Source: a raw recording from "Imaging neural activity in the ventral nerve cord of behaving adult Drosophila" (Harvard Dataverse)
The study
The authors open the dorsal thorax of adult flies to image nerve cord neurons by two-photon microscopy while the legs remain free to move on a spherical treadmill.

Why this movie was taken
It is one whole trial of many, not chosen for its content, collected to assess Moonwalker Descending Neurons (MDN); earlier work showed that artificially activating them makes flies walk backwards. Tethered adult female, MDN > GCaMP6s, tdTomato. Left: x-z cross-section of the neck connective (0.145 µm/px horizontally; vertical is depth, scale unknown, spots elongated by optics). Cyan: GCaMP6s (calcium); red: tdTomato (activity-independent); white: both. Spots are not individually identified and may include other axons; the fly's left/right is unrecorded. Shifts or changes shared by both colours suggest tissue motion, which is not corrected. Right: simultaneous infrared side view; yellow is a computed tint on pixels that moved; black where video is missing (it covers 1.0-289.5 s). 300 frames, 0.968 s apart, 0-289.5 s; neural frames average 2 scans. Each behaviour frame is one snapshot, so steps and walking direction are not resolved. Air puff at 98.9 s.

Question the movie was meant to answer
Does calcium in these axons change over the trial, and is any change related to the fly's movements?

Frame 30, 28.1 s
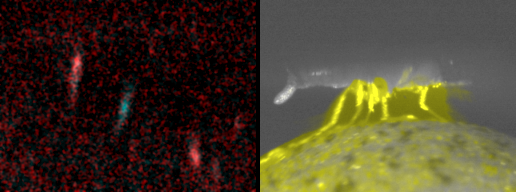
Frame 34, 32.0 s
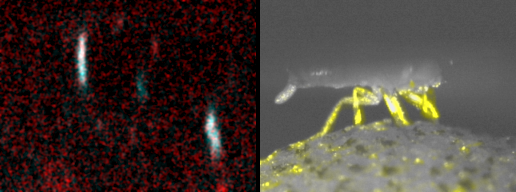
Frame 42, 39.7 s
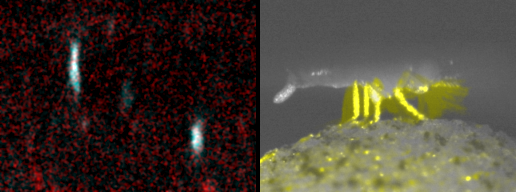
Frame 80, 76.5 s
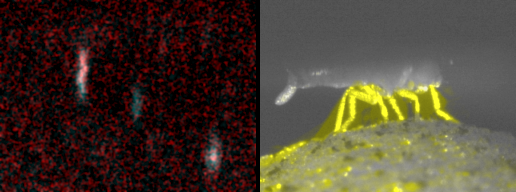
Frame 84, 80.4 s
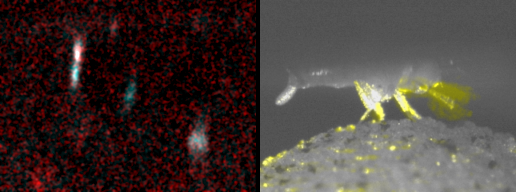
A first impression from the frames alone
Shared MDN-line calcium rises begin before the fly stops and decay once it stands. Seen: GCaMP6s rises more than threefold between 60.0 and 62.0 s while the fly still steps, peaks at 62.9-63.9 s as the ball stills, then fades toward baseline by 68 s. Similar late-bout rises occur near 18, 32, 46, 82, 131, 162 and 224 s, and the 20-stop average in my summary shows the same order. Known: MDNs are best known for driving backward walking, and they connect to Pair1 neurons whose activation arrests forward walking. Inference: spontaneous MDN bursts may help end forward bouts even when little backward walking follows. GCaMP6s is slow, so firing would lead the calcium peak, but 1 s sampling cannot fix the lead precisely. Correlation does not show cause.

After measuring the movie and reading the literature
"Walk backward" neurons sometimes light up before stops
Calcium in axons thought to command backward walking rose shortly before 12 of 25 brief stops in one fly and 4 of 7 in a second, but a third fly showed no clear lead (5 of 20 stops), and unseen backward steps, slowing or a switch to grooming could explain it as well as a braking role.

Moonwalker descending neurons (MDNs) make flies walk backward when activated. The reader saw two axons brighten just before this fly stopped and proposed that spontaneous MDN bursts help end forward bouts.

The limits come first. Cause cannot be tested on these files. A strict onset test found large-rise onsets before only 5 of 25 stops in this movie. A search for backward ball shifts near rises was null (7 of 28 against 13 of 78, p=0.24). In one of three flies the lead is absent.

The event itself is real. From 60.0 to 62.0 s the GCaMP/tdTomato ratio rose 2.3-fold in the left axon and 4.4-fold in the right while the ball still turned; the ball stilled at 62.9-63.9 s and the ratio was near baseline by about 68 s. Red rose by 20-45%, so some brightening is shared motion, and the peak is clipped, so its size and time are imprecise. Afterwards the fly swept its forelegs, as in grooming, rather than simply standing.

A looser measure supports enrichment. In the three frames before 25 brief stops the ratio rose by 0.43 on average (shift p<0.004; against walking without a stop, p=0.002). A rise above 0.5 preceded 12 of 25 stops, against 22% of walking frames. The effect survives ending the window one or two frames early, so a one-frame sync error does not explain it. Red and a control green axon are not significantly stop-locked. Yet 13 of 25 stops lack such a rise, a large rise near 255 s came with slowing only, and the rise-then-stop count is significant in only 4 of 12 settings.

Fly 2 agrees (4 of 7 stops, p=0.015) but fades at stricter ball thresholds. Fly 1 does not: 1 of 6 and 4 of 14 stops, and in trial 1330 calcium rises after the stop (+0.49, p<0.004). Calcium there can stay high for many seconds of standing, so "decays once it stands" is not general.

The source paper, on this dataset, reports MDN events before brief backward walking and plots event-aligned ball rotations. A fly turning from forward to backward must slow, so some pre-stop rises are expected. I could resolve direction in only 8-18% of moving frame pairs, not in the target, so I neither show nor exclude reversals. A Pair1-type brake is plausible from larval and adult activation work, but untested here.

Verdict: a moderate pre-stop enrichment in two of three flies, most likely known MDN transients at breaks in forward walking. Signed ball velocity from the archive, aligned to stops with and without backward steps, would decide.

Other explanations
(1) MDN activity helps end forward bouts without backing up, perhaps through Pair1: about 15%. For: pre-stop enrichment in 2 of 3 flies; Pair1 activation arrests adult forward walking. Against: onsets precede only 5 of 25 main stops; no lead in fly 1 (5 of 20) and a rise after the stop in 1330; rises without stops (main 255 s, fly 1 59, 130, 233 s, fly 2 102, 201 s); no perturbation.
(2) Stop-related, postural or sensory activity, or grooming onset, with no causal role: about 20%. For: the post-stop rise in 1330, foreleg sweeping after the target stop, rise at the puff. Against: windows ending before the stop are positive in fly 3 and, one frame early, in fly 2.
(3) Chance and choice of settings: about 10%. For: setting dependence, one animal carrying most events, null onset test. Against: two different nulls agree in two flies.
(4) Motion, focus or display clipping: about 5%. For: red up 20-45% in the target, clipping at peak. Against: ratio up several-fold before clipping; red and the control green axon not significantly stop-locked in any of the 4 movies.

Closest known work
NEAREST: PMC6197219 (opened; source): same neurons, indicator and dataset; MDN events precede brief backward walking. What is left as new is only the alignment to stops, seen in 2 of 3 flies.
PMC6097840 (opened, passages): larval MDNs activate Pair1 to halt forward crawling and A18b to start backward crawling; MDN CaMPARI signal in backward, not forward, crawling. Same proposed logic; larva.
PMC8298091 (opened, passages): adult MDN-Pair1 link persists; Pair1 activation arrests forward walking while small movements such as grooming continue. Activation, not spontaneous MDN recording.
PMC7710706 (opened, passages): MDN switches leg circuits from resting or forward to backward walking; activation.
PMC11446846 (opened, passages): halting neurons; MDN treated as a backward-walk neuron.
PMC9605690 (opened, passages): descending-neuron population imaging; backward walking rare, brief and not analysed.
PMC13001486 (opened, one passage): on MDN optogenetic activation controls went backward, Inx8-knockdown flies paused.

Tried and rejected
Strict onset test: 5 of 25 main stops preceded by an onset, so not supportive. Backward shifts near rises: null, 7 of 28 against 13 of 78, p=0.24; ratio change during resolved backward against forward pairs: null, p=0.70. Control traces aligned to stops: red p=0.11-0.65 on the shift and walking nulls except fly 2 walking null 0.07; other green axon p=0.12-0.27 shift; the rise-stop count for red or the unrelated axon p=0.16-0.83. Image defects: no repeated frames, but clipping inside the axons at the peak, which my first draft had not measured. Middle spot as ratio: unusable, its red is near zero. Circle fit failed for 1310; 1330 geometry of the same fly used. Averaging: two scans per frame, 1-s sampling and slow GCaMP6s blur order by about a frame; they can move the apparent lead but would not by themselves make a stop-locked rise. Excerpting: the target is among the strongest events; without it 6 of 8 (p=0.04).

